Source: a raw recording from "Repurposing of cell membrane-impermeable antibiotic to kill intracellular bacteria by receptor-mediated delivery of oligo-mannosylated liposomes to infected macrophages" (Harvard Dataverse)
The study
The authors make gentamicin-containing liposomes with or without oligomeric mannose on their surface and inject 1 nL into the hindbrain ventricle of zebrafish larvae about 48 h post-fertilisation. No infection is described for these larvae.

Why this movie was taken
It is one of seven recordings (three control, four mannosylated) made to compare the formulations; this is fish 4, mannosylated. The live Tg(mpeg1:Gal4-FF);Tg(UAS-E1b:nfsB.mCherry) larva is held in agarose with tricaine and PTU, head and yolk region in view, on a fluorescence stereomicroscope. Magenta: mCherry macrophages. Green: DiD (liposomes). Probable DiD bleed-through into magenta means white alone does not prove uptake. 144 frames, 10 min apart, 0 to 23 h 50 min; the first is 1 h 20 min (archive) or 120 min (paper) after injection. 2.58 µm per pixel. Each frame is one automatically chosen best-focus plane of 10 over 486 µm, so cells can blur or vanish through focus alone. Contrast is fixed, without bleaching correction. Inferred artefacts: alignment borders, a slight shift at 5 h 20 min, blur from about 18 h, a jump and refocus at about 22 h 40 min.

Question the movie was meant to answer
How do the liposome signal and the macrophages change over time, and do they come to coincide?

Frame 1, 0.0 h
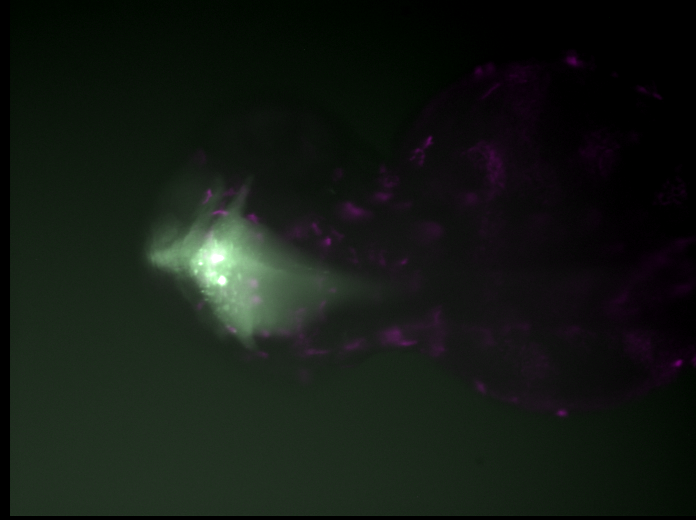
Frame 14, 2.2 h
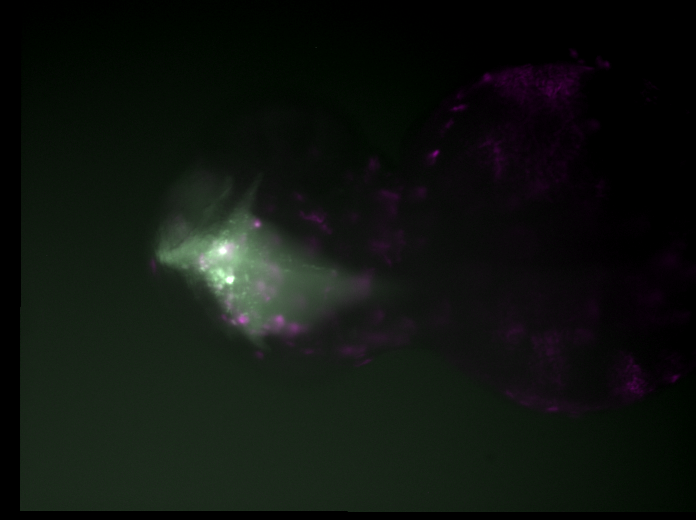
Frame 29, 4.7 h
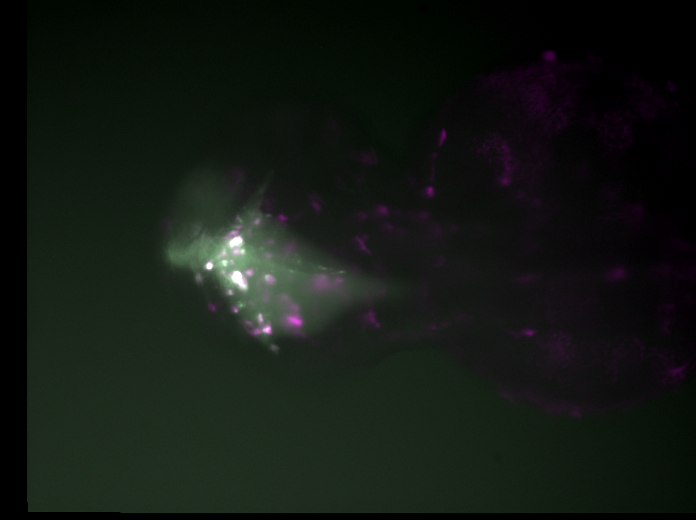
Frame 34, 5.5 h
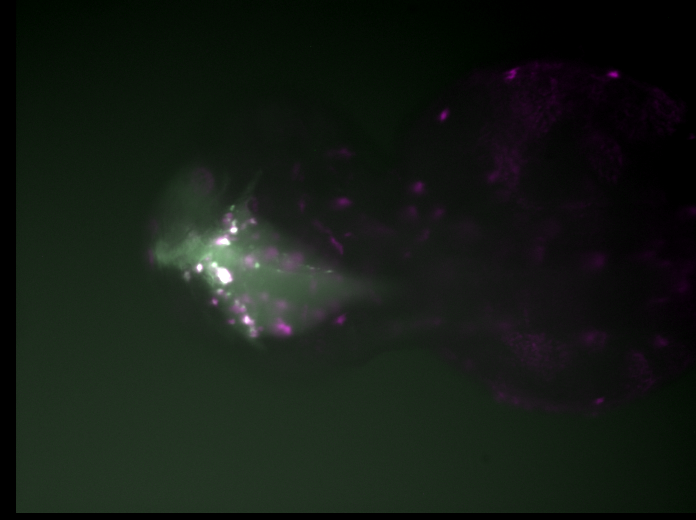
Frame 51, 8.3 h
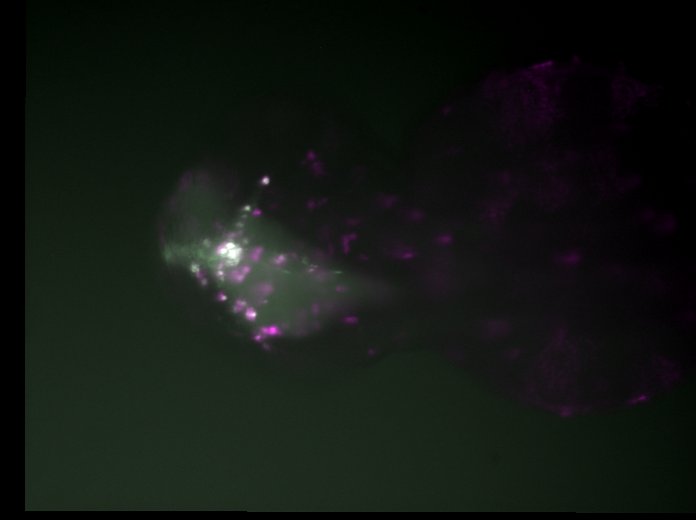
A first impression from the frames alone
A stationary macrophage fills with DiD over about two hours. One mCherry body holds its place from 2.5 to 4.7 h. My earlier note measured its DiD rising about 2.6-fold while mCherry rose about 1.2-fold. Focus would raise both labels, and bleed-through runs from DiD into mCherry, so liposome gain by this cell is the best reading. This is the movie's nearest thing to an uptake rate for a single cell. Surface binding, or a DiD body settling above it, remains possible.

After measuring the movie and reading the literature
Liposome gain comes from a second body arriving
A macrophage that seemed to soak up liposome dye over two hours showed no measurable gain until a second, already dye-bright body reached it and the two were measured as one spot; whether any dye passed into the cell was not testable.

The tests that would settle this, z position and unclipped brightness in the raw planes and a membrane or lysosome marker, could not be run. What follows concerns one event in one fish.

The reader saw a stationary macrophage whose DiD rose 2.6-fold over two hours while mCherry hardly changed, and took this as uptake. The end points hold: DiD 57 to 131, mCherry 106 to 162 between frames 16 and 29, although mCherry is partly clipped.

The course between them does not fit steady uptake. In all ten frames before contact DiD stays at 50-81, with no slope (-0.14 +/- 1.06 per frame; a slow rise up to about 2.3 is not excluded). It doubles between frames 25 and 26 and then stays level. Other bodies nearby show no DiD change at that moment (40.6 to 39.7), so focus did not cause the step.

The images show the cause. A second DiD-bright body approaches during frames 21-25; two lobes are seen at 26-27, one spot at 28-32, two lobes at 33 and one at 34. The two bodies together hold 137 DiD units at frame 25 and the spot 131 at frame 29. An aperture round both gives 5131 at frame 25 and 5904 at frame 33.

Several measurements limit this. Aperture values at frames 26-32 are clipped and are lower bounds. Fits that extrapolate past clipping give a total 1.4-1.5x higher at frames 28-30, in both labels, so some real gain after contact is possible; focus brightening of 1.2-1.3x in other bodies' DiD may explain part. The second body's mCherry is nearly all what bleed-through would give, so it may be a macrophage, debris or a liposome clump, and the first cell may have engulfed it. Contact or overlap (about 60%) and engulfment or fusion (about 28%) are both open.

This is not a general rule. In six fish, 18 of 69 sudden DiD jumps had a loaded neighbour, against 248 of 1950 other frames; 51 had none. Only one clear similar event was found elsewhere, in fish 6. An automatic count of merges and splits failed inspection and is not used. Slow rises in other fish, including one control, may be real filling but are confounded by focus and haze.

A single best-focus plane at 2.58 um per pixel with fixed contrast can itself make two bodies look like one. The paper could not be read. PMC6746390 (opened) shows cargo exchange between phagocytes in zebrafish; nothing new is established here beyond a warning not to use this cell as an uptake rate.

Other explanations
1. Gradual uptake by one cell (the reader's): no slope in ten frames and a one-interval step at contact; slow gain below about 2.3 units per frame, or after f28 beyond clipping, is not excluded. About 5%.
2. Packet uptake: B is a liposome clump, debris or weakly labelled cell that A engulfs, or the two fuse. For: B's mCherry is nearly all explained by bleed-through; single spot f28-32. Against: two lobes at f33. About 28%, included in the arrival explanation.
3. Identity exchange, A leaving and B staying: both resolved at f26-27, and B alone (80) is dimmer than the later spot (131). About 4%.
4. Focus or haze alone: reference bodies show no DiD rise at f25-26 (40.6 to 39.7), and focus does not create B. About 3%; it may add to the excess at f28-30.
mCherry clipping exaggerates the difference between labels but does not cause the DiD step.

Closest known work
PMC6746390 (opened, passages): conidia pass from neutrophils to macrophages in live zebrafish, and it cites macrophage-to-macrophage transfer of conidia and bacteria. Same: cargo moving between phagocytes. Differs: transfer resolved there; here cargo is liposomes and transfer is not shown.
PMC7371701 (opened, passages): liposomes colocalise with mpeg1:GFP macrophages at 1 hpi in zebrafish. Same: liposomes in macrophages. Differs: intravenous, higher magnification.
PMC7600949 (abstract only, not opened): nanoparticles pass between macrophages and cancer cells.
PMC10820749 (abstract only, not opened): dying cells pass from Müller glia to microglia in zebrafish retina.
What is left as new: nothing established; a warning about measuring this event.

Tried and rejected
Withdrawn on checking: (a) 'merges and splits are equally common, in mannose and control fish': most detector hits fail by eye, fish 2 had none and fish 1 one doubtful merge, and the detector itself required near-additive DiD; (b) 'B is mCherry-positive'; (c) a general statement that contact mimics filling (51 of 69 jumps had no neighbour).
Slow DiD rises in stationary bodies of fish 6 (18 to ~100), fish 5 (7 to ~65) and control fish 1 (3 to 41) could be true filling, but mCherry contrast or haze changes with them: undecided. The tracker did not list A as one long track.
Could not be run: z position and unclipped intensity (raw 10-plane stacks), membrane or lysosome marker.

